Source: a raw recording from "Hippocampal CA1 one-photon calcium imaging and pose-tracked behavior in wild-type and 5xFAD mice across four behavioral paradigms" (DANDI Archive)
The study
A collection of one-photon miniscope recordings from dorsal hippocampal CA1 of freely moving wild-type and 5xFAD (Alzheimer's model) mice in open fields and a contextual fear task, some given saline or the NMDA-receptor blocker MK-801. It was made for asking how CA1 cells represent place, movement, objects and context.

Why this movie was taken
It is one of many recordings, not chosen for what it shows. A wild-type male, 13 months old, explores a round 98 cm arena on day 2 of 3, about 6 min after saline (control). GCaMP6s brightens as calcium rises in active neurons. Left: fluorescence, fixed contrast. Right: local dF/F above each pixel's 30th percentile, diffuse background removed, black 0 to white +41.5%; field-wide changes show only on the left. 178 frames, 0-59.43 s, each averaging 10 raw frames (about 0.34 s), starting 27 s into the session; 2.29 µm pixels. Motion-corrected by the authors; lossy compression leaves blocky texture. Scored: faster running (about 10 cm/s or more) near 2-10, 24-30, 32-36 and 40-46 s; slow (1-3 cm/s) near 12-22 s and mostly after 46 s, except 50-54 s; rearing 0-0.6, 37.2-37.8, 58.2-59.4 s; by the wall except 40.7-42.7 s (middle zone).

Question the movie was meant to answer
Where and when does CA1 calcium change during exploration, and does it relate to locomotion, rearing or position?

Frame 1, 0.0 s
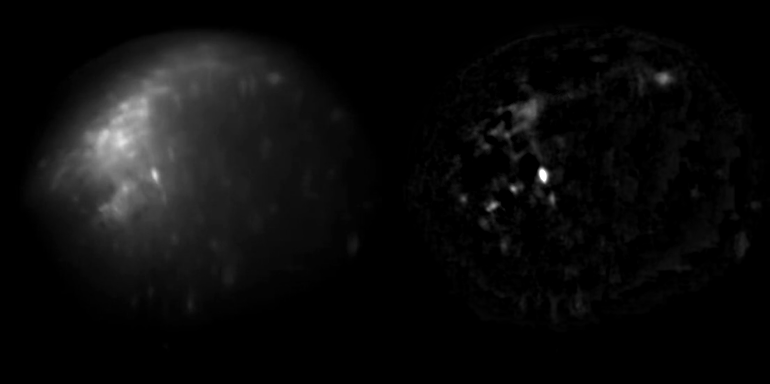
This is dorsal CA1 in a freely exploring mouse, where pyramidal cells combine CA3 and entorhinal input while local interneurons keep their firing sparse. From other work, many of these cells are place cells: each fires in bursts when the animal crosses a particular part of an arena, and running strengthens the theta rhythm that organises this firing. Spikes open voltage-gated calcium channels, and GCaMP6s reports the calcium rise, fading over about a second or more, so a bright cell may have fired shortly before the frame. Saline leaves NMDA receptors unblocked, making this a baseline for asking whether calcium follows speed, rearing or position.

Now, as the mouse rears by the wall, CA1 is sparsely active. One compact, soma-sized source beside the brightest tissue exceeds the dF/F scale, so that cell has probably been firing; one frame cannot tell a single burst from a longer train. A few weaker neighbours and a lone source across the field are modestly raised, while most of the field stays near baseline. The bright tissue probably holds more indicator or lies in better focus; its patchy, broader dF/F rise may mix neuropil with out-of-focus cells. One frame cannot tie any of this activity to rearing or place.

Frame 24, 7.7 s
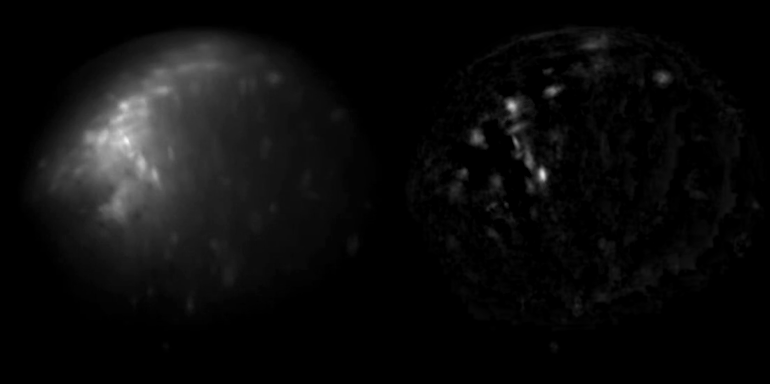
CA1 both changes which cells are active and brightens as a whole as the mouse goes from rearing to a fast run along the wall. Raw fluorescence across the field first falls until about 3.4 s, then climbs by about 11% by 7.7 s as the run develops. Neuropil and out-of-focus cells responding to movement could cause this, but blood volume or a change in light transmission could too.

Against that background the weaker sources on the lower side of the bright tissue fade over the first 3-4 s. Others then rise in turn: one at the tissue's outer side by about 4 s, one near its upper end by 5 s, a third beyond it by 6.4 s, and finally a chain of elongated sources leading toward the persistent bright cell. This staggered turnover is what place cells would give as the animal crosses successive fields, but a single run cannot separate position from speed. The elongated shapes may be tilted somata, dendrites or overlapping cells.

The brightest cell dims only gradually over nearly 8 s, too slowly for one brief burst, so it probably kept firing or cleared calcium unusually slowly. The lone distant source loses about a third of its signal but outlasts the rear, so neither tracks rearing alone.

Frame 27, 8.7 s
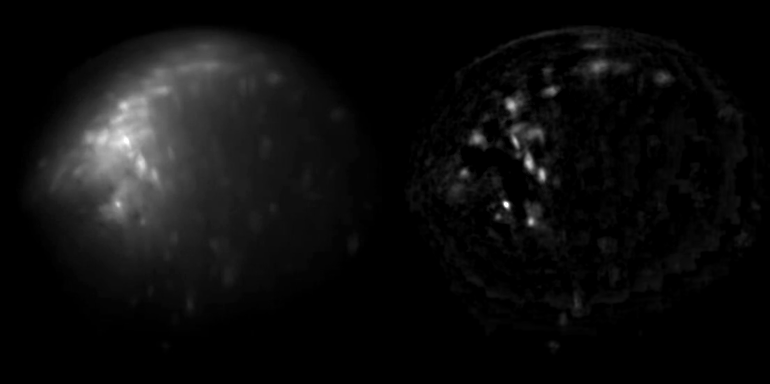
CA1 recruits another group of cells while the mouse is still running fast along the wall, and the whole field brightens with them. Two cells at the lower end of the bright tissue were near baseline until about 8 s. Both then rise within about a second, the more compact one strongly enough to show in raw fluorescence and to brighten further by 8.7 s. So abrupt a rise suggests a burst of spikes in each. Weak, diffuse signal precedes and surrounds the second cell, perhaps from its dendrites, neuropil or an out-of-focus neighbour.

In the chain, the elongated source beside the persistently bright cell climbs steadily and now rivals it, while that cell dims a little more. An arc-shaped source also appears higher up. A broad patch near the field's upper edge strengthens too, but raw fluorescence everywhere rises by about 9% in the same second, so part of that patch may be diffuse light rather than local firing. Earlier-recruited sources mostly persist, so cells are being added faster than calcium clears. Because running continues throughout, speed alone does not explain which cells join now; newly entered place fields could, but one pass cannot show it.

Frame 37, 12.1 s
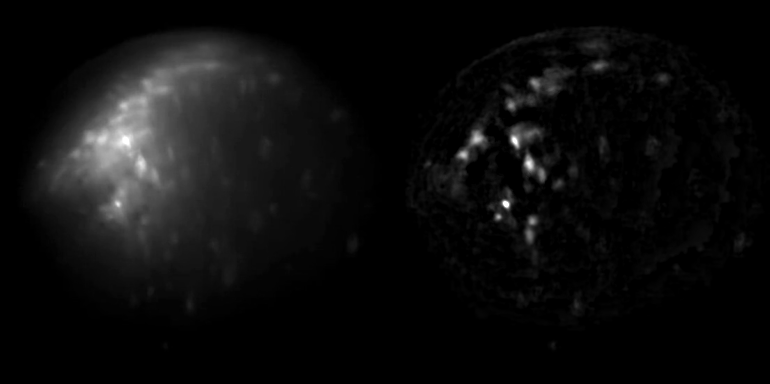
CA1 keeps exchanging active cells as the mouse brakes from its fast run to a slow walk, so activity does not simply collapse with speed. A source at the outer margin of the bright tissue emerges by 9.7 s and strengthens by 10.4 s beside an already active neighbour. Another group joins near the upper end at about 10.4 s, broadening into a patch that may include dendrites or out-of-focus cells. Two elongated cells in the chain brighten again around 11.1 s, suggesting renewed firing.

Meanwhile, the long-persistent cell in that chain finally fades, and the less compact of the two lower sites decays until about 11.1 s before a partial rise there and just below it. The compact cell recruited at 8.1 s stays at the display ceiling, which hides any partial decay, though more than 3 s suggests repeated bursts. New place fields or deceleration-linked input could both drive these late recruits; GCaMP6s's slow decay also carries run-time activity into the slowing.

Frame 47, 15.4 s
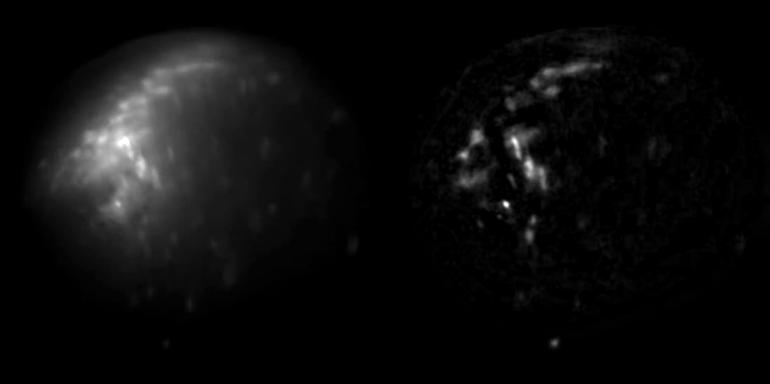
CA1 keeps recruiting cells as the mouse creeps along the wall at 1-3 cm/s, and several join almost together. Around 14.1-15.1 s a source in the chain climbs roughly fourfold in a second, its upper neighbour's signal extends downward, and a diffuse patch emerges below the outer-margin pair, all within about 1.5 s. Such grouping at low speed could reflect shared input, head turning or ripple-linked reactivation, none measured here. The spreads probably reflect overlapping cells, dendrites or neuropil rather than calcium travelling between cells.

An isolated spot also rises abruptly by 12.8 s and stays raised. It lies beyond the lit tissue, where resting light is almost nil and dF/F is inflated, so it may be a cell seen through the lens margin or stray light, and is weak evidence about firing.

Meanwhile the outer-margin pair and the small companion of the compact cell decay, the compact cell's footprint shrinks as its firing probably wanes, and field-wide fluorescence slips by about 6%. At this speed the animal covers only about 3-10 cm, less than many place fields, so position alone explains new recruitment less easily.

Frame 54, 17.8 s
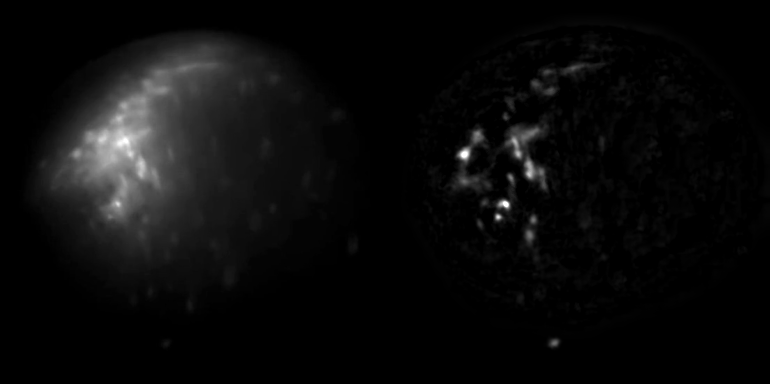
CA1 restarts firing in a few cells as the mouse keeps creeping along the wall, while most other active sources decline. The compact lower cell keeps shrinking until 16.1 s, then by 16.8 s abruptly brightens and broadens. A new burst probably refilled it with calcium, although the wider, arc-like footprint could include an overlapping neighbour. Its small companion returns by 17.5 s, and the lower cell of the outer-margin pair climbs from 17.1 s to the display ceiling by 17.8 s.

These onsets spread over about a second, so one synchronous ripple is unlikely to explain them all. Renewed firing in cells already recruited during the run or braking fits overlapping fields or reactivation, but the data cannot separate these.

The upper-end group fades gradually, as does much of the chain, consistent with declining firing and calcium clearance. The lone distant source seen during the first rear has almost faded after a steady decline, while the separate spot beyond the lit tissue dips and recovers. Raw fluorescence across the field has dropped by about 13% since 12 s, following the mouse's slowing even as these single cells restart.

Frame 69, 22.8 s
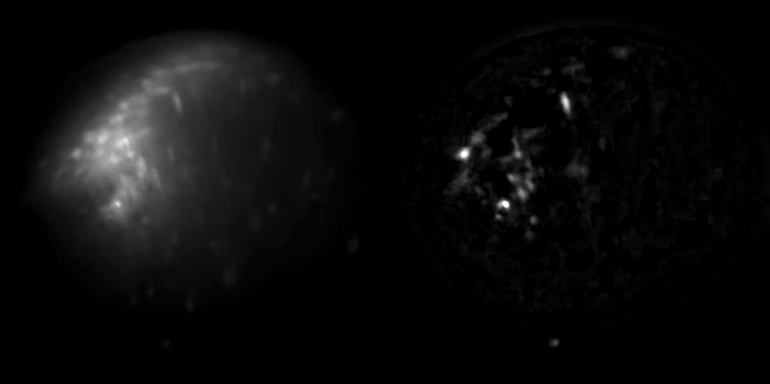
CA1 drops to a smaller active set through the end of the slow walk, then adds a new cell as the mouse moves out of that phase, shortly before the next scored fast run. The upper-end group and much of the chain fade over several seconds, as expected when firing wanes and calcium clears, and field-wide fluorescence reaches its low for this slow spell at about 20.8 s. Two exceptions interrupt the decline: the lower chain gains signal by 18.8 s before dimming, and one of the pair below it brightens again at 20.1-20.8 s.

Two other sites resist the decline. The lower outer-margin cell stays bright for 5 s, so it probably keeps firing. The compact lower source narrows by 18.8 s and then broadens into an arch by 19.5 s, its added part appearing beside the original peak, which strengthens the case for an overlapping second cell.

By 22.8 s an isolated elongated cell inside the upper tissue, near baseline at 22.2 s, is bright even in raw fluorescence, suggesting a burst. A place field or movement-initiation input could drive it; one event cannot decide.

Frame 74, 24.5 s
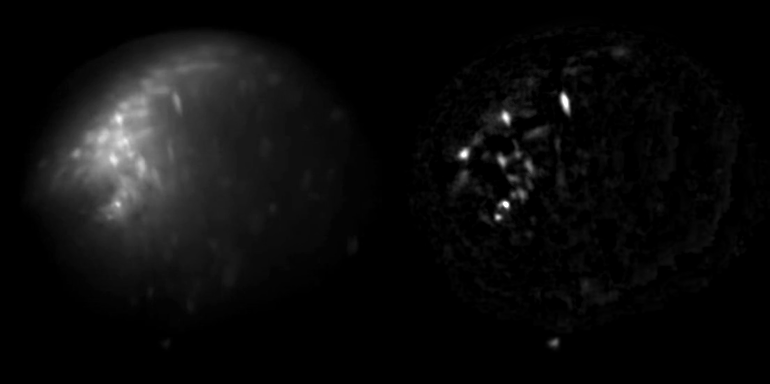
CA1 rebuilds its active set as the mouse speeds up from its slow walk, with several cells starting to fire just before the scored fast run begins at about 24 s. Field-wide raw fluorescence also recovers by about 14%, so here a general brightening and selective recruitment coincide. The isolated elongated cell brightens until about 23.2-23.5 s and then holds steady in raw fluorescence too, so it probably fired a train of spikes rather than a single short burst. A compact cell at the upper end of the band leading from the outer-margin cell emerges by 23.2-23.5 s and is strong by 23.8 s, as is another inside the bright tissue. The small companion of the compact lower cell also climbs by 23.8 s while raw fluorescence of its saturated neighbour does not rise, which supports their being separate cells.

The lower chain peaks around 23.2-23.5 s and then eases, and the outer-margin cell dims slightly, so cell-level change remains selective. Because these onsets cluster around acceleration, speed-related drive or the start of theta is plausible. However, the mouse is also covering new ground, so place fields remain equally possible.

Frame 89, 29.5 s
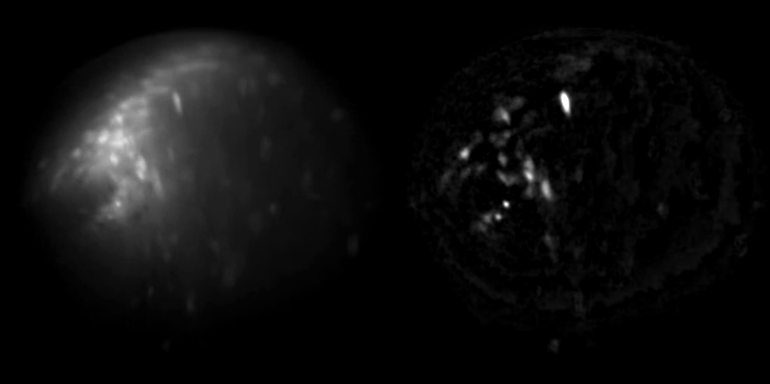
CA1 hands activity from one set of cells to another during the fast run, even though running continues throughout. The cells recruited around acceleration decline: the compact cell at the upper end of the band dims, while a diffuse patch beside it rises by 25.5-26.2 s and then ebbs. The outer-margin cell and the compact lower cell weaken only gradually, over several seconds, slower than GCaMP6s decay alone, so their firing probably tapers rather than stops. In the chain, one elongated cell brightens by 25.5 s and eases, then its area brightens again by 28.9 s as another elongated source emerges beyond it and sharpens by 29.5 s. This sequence fits successive place fields better than a uniform speed signal, but one pass cannot prove it.

The isolated elongated cell stays at the display ceiling, although 5 s of running covers roughly 80 cm. In raw fluorescence it holds level until 28.5 s and then steps up by about 40% within a second, so it fired a second train late in the run. Repeated firing across a large field, or another sustained drive, is plausible. The spot beyond the lit tissue fades over the same seconds.

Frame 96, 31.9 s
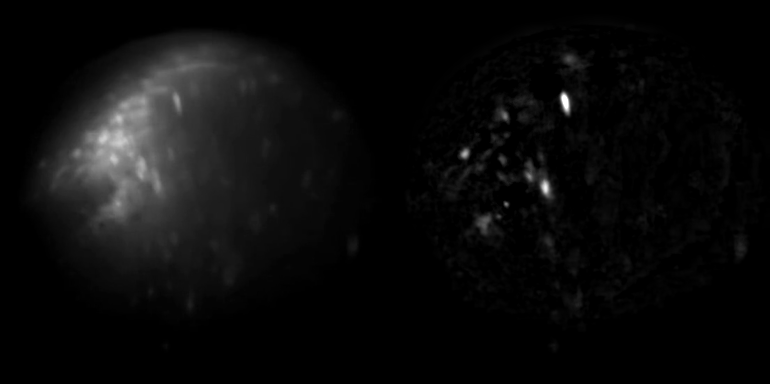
CA1 trims its active set as the mouse comes off the fast run into the brief gap before the next scored bout, and few new cells join. The compact lower cell and its small companion fade together, steadily over about 2 s. This fits both having stopped firing, with calcium clearing at GCaMP6s's slow pace. The upper-end sources and the inner elongated cell of the chain also decline.

The outer chain cell behaves differently: it eases until about 30.2-30.9 s, then brightens clearly by 31.6-31.9 s while its neighbour dims. It therefore probably fired again, before fast running is scored to resume. A diffuse patch beside the fading lower pair also strengthens by 30.2 s and holds, perhaps neuropil or out-of-focus cells.

The isolated elongated cell stays at the display ceiling through the gap, so continuous fast running is not needed to keep it bright. Sustained firing is likely, though saturation could hide some decay.

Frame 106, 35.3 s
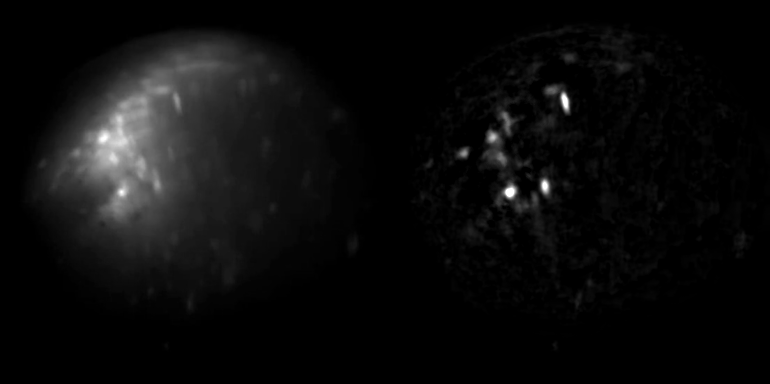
CA1 brings in two cells at different moments of this fast run, rather than all at once. A compact cell inside the bright tissue climbs gradually from about 32.2 s, as the scored run begins, and plateaus by 34.6 s, bright in raw fluorescence too. At the lower end, a cell that is faint at 34.2 s reaches the display ceiling by 34.9 s and grows further in raw fluorescence until about 35.6 s, so it probably fired a train of spikes. A fading remnant of the earlier lower group stays visible beside it at first, which suggests an adjacent cell rather than the same one restarting.

By 35.3 s weaker, branching or diffuse signals flank the upper cell, and another appears beside the isolated elongated cell; these may be dendrites, neuropil or blurred cells. Meanwhile the inner chain and the lower diffuse patch fade.

The upper cell starts close to run onset, so acceleration could drive it. The lower cell follows about 2 s later, which acceleration explains poorly; a newly entered place field fits better but remains untested. The isolated cell has now stayed bright for over 12 s, making a single small place field unlikely.

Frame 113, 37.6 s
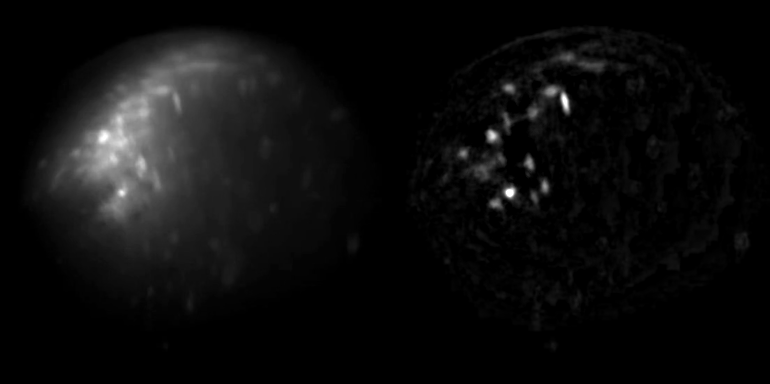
CA1 adds cells mainly as the mouse comes off its fast run, before it rears at about 37.2 s, so the rear itself did not trigger most of them. A cell beside the saturated lower cell and a small neighbour of the outer chain cell appear by 35.6 s. A compact inner-chain cell follows at 36.3 s and peaks near 36.9 s. Meanwhile the outer chain cell fades steadily, as expected when firing stops and calcium clears.

A blurred source also emerges at the end of the branching signal, and a thin line links the two from 35.9-36.3 s. This could be a dendrite, but aligned out-of-focus cells are possible.

Only one new source, in the upper tissue, matches the rear: faint at 37.3 s, clear by 37.6 s, while the source beside the isolated cell brightens. Rearing input or a place field could drive these. The arc strengthening along the upper edge is less trustworthy as local firing, because raw fluorescence over the whole field rises by about 7% in the same interval, trailing the run, and the tissue there moves by less than 1 µm; incompletely removed diffuse light fits better than tissue movement.

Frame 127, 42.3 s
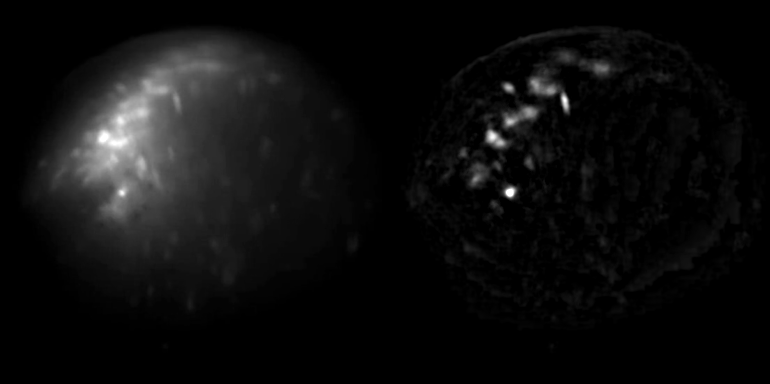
CA1 recruits cells in stages as the mouse drops from its rear, starts running at about 40 s and leaves the wall at about 40.7 s. The rear-associated upper cell peaks around 38.3-38.9 s, just after the rear ends, then loses only about a third over the next 4 s, too slow for GCaMP6s clearance after one brief train, so it probably keeps firing at a falling rate. The saturated lower cell swells until 39.3 s, probably with further firing, then shrinks. A curved neighbour joins the compact cell inside the bright tissue by 39.3 s, before the run.

Another source at the upper end builds from 40.0 s, the branching site brightens from about 41.0 s, and its blurred partner follows. The curved neighbour also starts climbing again at 42.0 s. These changes in the middle zone make position an attractive explanation, but running overlaps it. The near-joint rise of branch and partner fits a shared dendrite or overlapping cells. Meanwhile the outer chain sources fade.

The upper-edge sources persist through 40.6 s. Raw fluorescence over the whole field climbs by about 8% between 40.3 and 42.3 s as the run develops, so new local signals stand on a general brightening.

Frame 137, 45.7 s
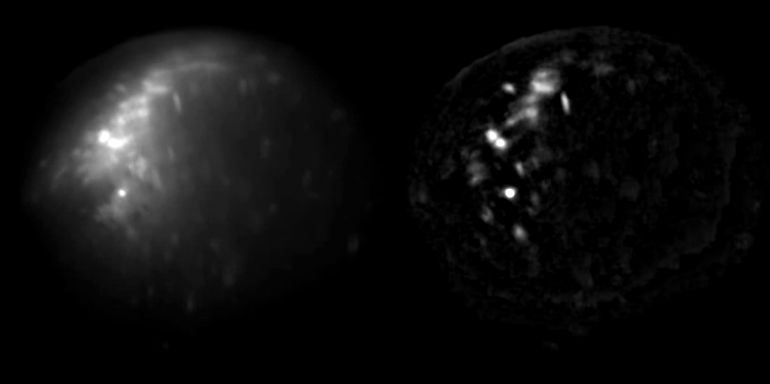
CA1 shifts its active set again as the mouse returns to the wall at about 42.7 s and keeps running, while field-wide raw fluorescence reaches its highest level of the recording so far, around 43-44 s. The branching signal peaks at about 42.6 s and its partner at 43.3 s, now one elongated band that then eases without vanishing. This is compatible with firing tied to the middle zone followed by slow calcium decline, although one visit cannot establish it. The upper-edge sources also fade.

The curved neighbour of the compact cell inside the bright tissue, already climbing before the return, continues to the display ceiling and resolves into a second compact peak, so these are probably two adjacent cells. Because its rise began in the middle zone, it cannot be assigned to the wall. The upper-end patch brightens and broadens by 44.7 s, and the lower cell enlarges again by 44.0 s, suggesting renewed firing.

By 45.3 s an abrupt new source below the lower cell, and then a weaker elongated one above it, suggest fresh bursts near the end of running; braking or new place fields could explain them. The isolated elongated cell remains bright after 23 s of varied behaviour and positions, further weakening a single-field explanation.

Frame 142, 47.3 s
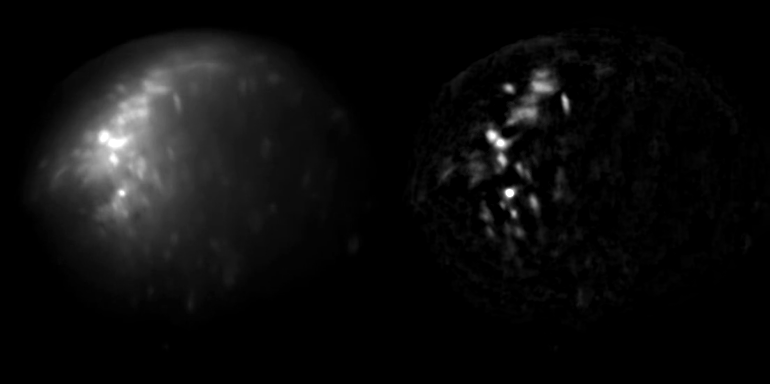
CA1 recruits a new cell as the mouse brakes from its run into slow walking, while several run-related signals decline. Just below the compact pair inside the bright tissue, a cell emerges at 46.0-46.3 s and strengthens through 47.3 s, when it also stands out in raw fluorescence. A climb over about a second suggests a short spike train. Braking-linked input or a newly entered place field could drive it.

Around the saturated lower cell, small sources appear by 46.7-47.0 s, with a longer one beside them by 47.0 s. They may be other cells or dendrites. Raw fluorescence over the whole field drops by about 6% within one frame at 47.0 s, so slight refocusing could contribute to these near-joint, weaker changes; sideways tissue movement is under 1 µm and explains them less well.

The source that appeared below the lower cell near 45.3 s fades within about 2 s, fitting a brief burst. The upper-end patch and the isolated elongated cell ease slightly, so firing there may be waning, but the compact pair and lower cell remain near the ceiling despite the slowing.

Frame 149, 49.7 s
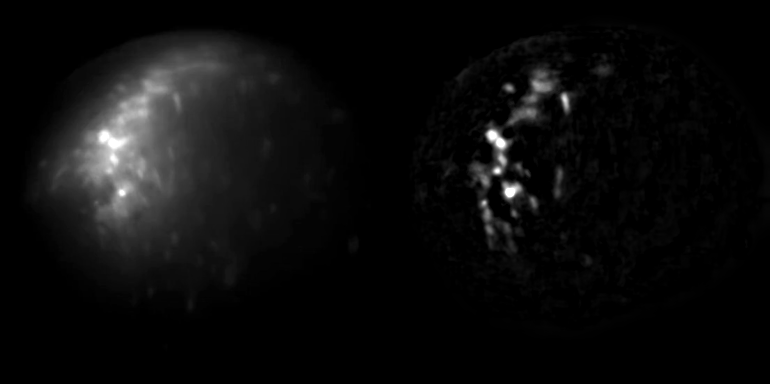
CA1 keeps starting local bursts while the mouse walks slowly, so low speed does not silence it. Just below the cell recruited at 46.3 s, a small compact source emerges by 47.7-48.3 s and strengthens through 49.7 s as that cell dims slightly, which suggests a separate cell firing a short spike train. The saturated lower cell gains a side lobe by 48.3 s that is strong by 49.0 s. Because it grows on one side only, it is probably an adjacent cell; it lies on the opposite side from the neighbour seen at 35.6 s, so a different one.

On the outer side, a bright spot appears by 48.3 s and joins a beaded row leading away from it. This could be a dendrite or aligned cells, though slight refocusing may also alter such weak structures. An elongated source on the inner side strengthens too, while the small sources around the lower cell fade.

These onsets precede the faster spell from 50 s (about 5-7 cm/s). With little distance covered, head direction, non-theta reactivation or movement preparation are possible alongside place. Field-wide fluorescence meanwhile falls by about 7%, so single-cell recruitment and the general signal move in opposite directions here.

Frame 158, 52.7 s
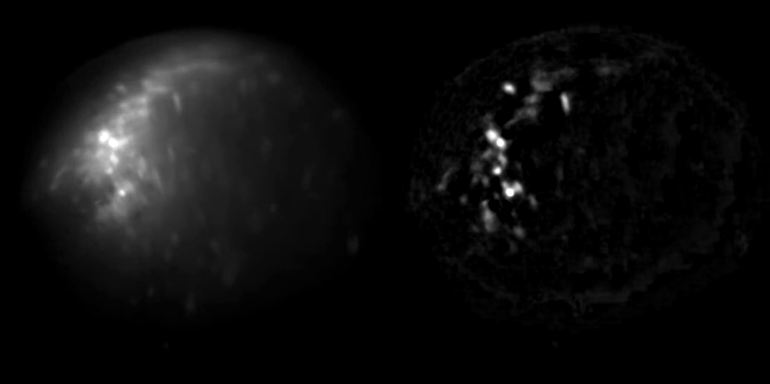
CA1 trims its cell-level activity as the mouse moves faster from about 50 s, yet its field-wide fluorescence rises by about 10%, so the two signals separate. The elongated inner source fades steadily to near baseline by 52.4 s, and the compact pair, the saturated lower cell and its side neighbour shrink slowly, as expected when firing wanes. The beaded row loses its far reach and becomes a patch.

Against this decline, a compact spot near the row's inner side emerges by 50.7 s and holds for about a second. It is the same site that burst at 45.3 s while the mouse was ending its run, so its firing recurs. A compact upper cell, weak until 51.7 s, brightens sharply by 52.4 s, also in raw fluorescence, so it probably fired a burst. This is the cell that rose at the 37.2 s rear; firing again on all fours shows it is not rearing-specific. Its onset about 2 s into the movement fits a newly entered place field better than movement initiation, though one event cannot decide.

A thin outer-margin source appears by 52.0-52.4 s, as the field brightens, so diffuse light may contribute.

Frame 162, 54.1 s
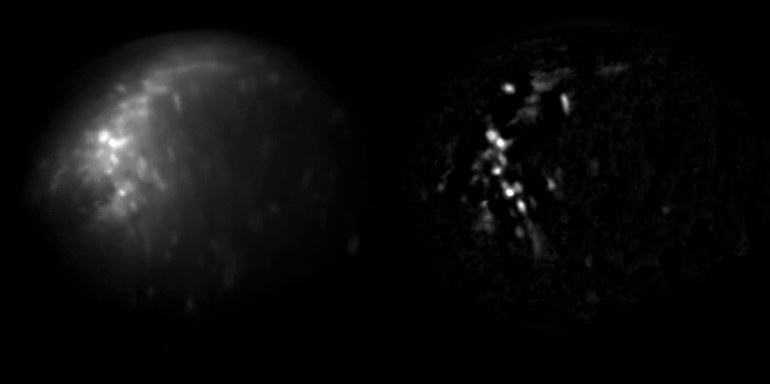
CA1 adds a small local group late in the faster movement, just before the mouse slows at about 54 s, while most earlier sources hold or fade. Just below the saturated lower cell, a compact neighbour emerges at 53.4 s and brightens steadily through 54.1 s, so it probably fired a short spike train. A broad, faint streak reaching away from it strengthens over the same frames. This could be its tilted dendrite, but the width also fits neuropil or blurred cells. A separate inner-side source follows by 53.7 s. Because these onsets precede the scored slowing, a new place field or early braking could drive them.

The side neighbour of the lower cell and the compact upper cell ease gradually, as expected after firing. The thin outer-margin source loses about a quarter of its signal but remains, while field-wide fluorescence drops by about 11%; a weak cell or neuropil therefore stays possible there. These local rises occur against a falling field with tissue movement under about 1 µm, so they are unlikely to be products of brightening or shift.

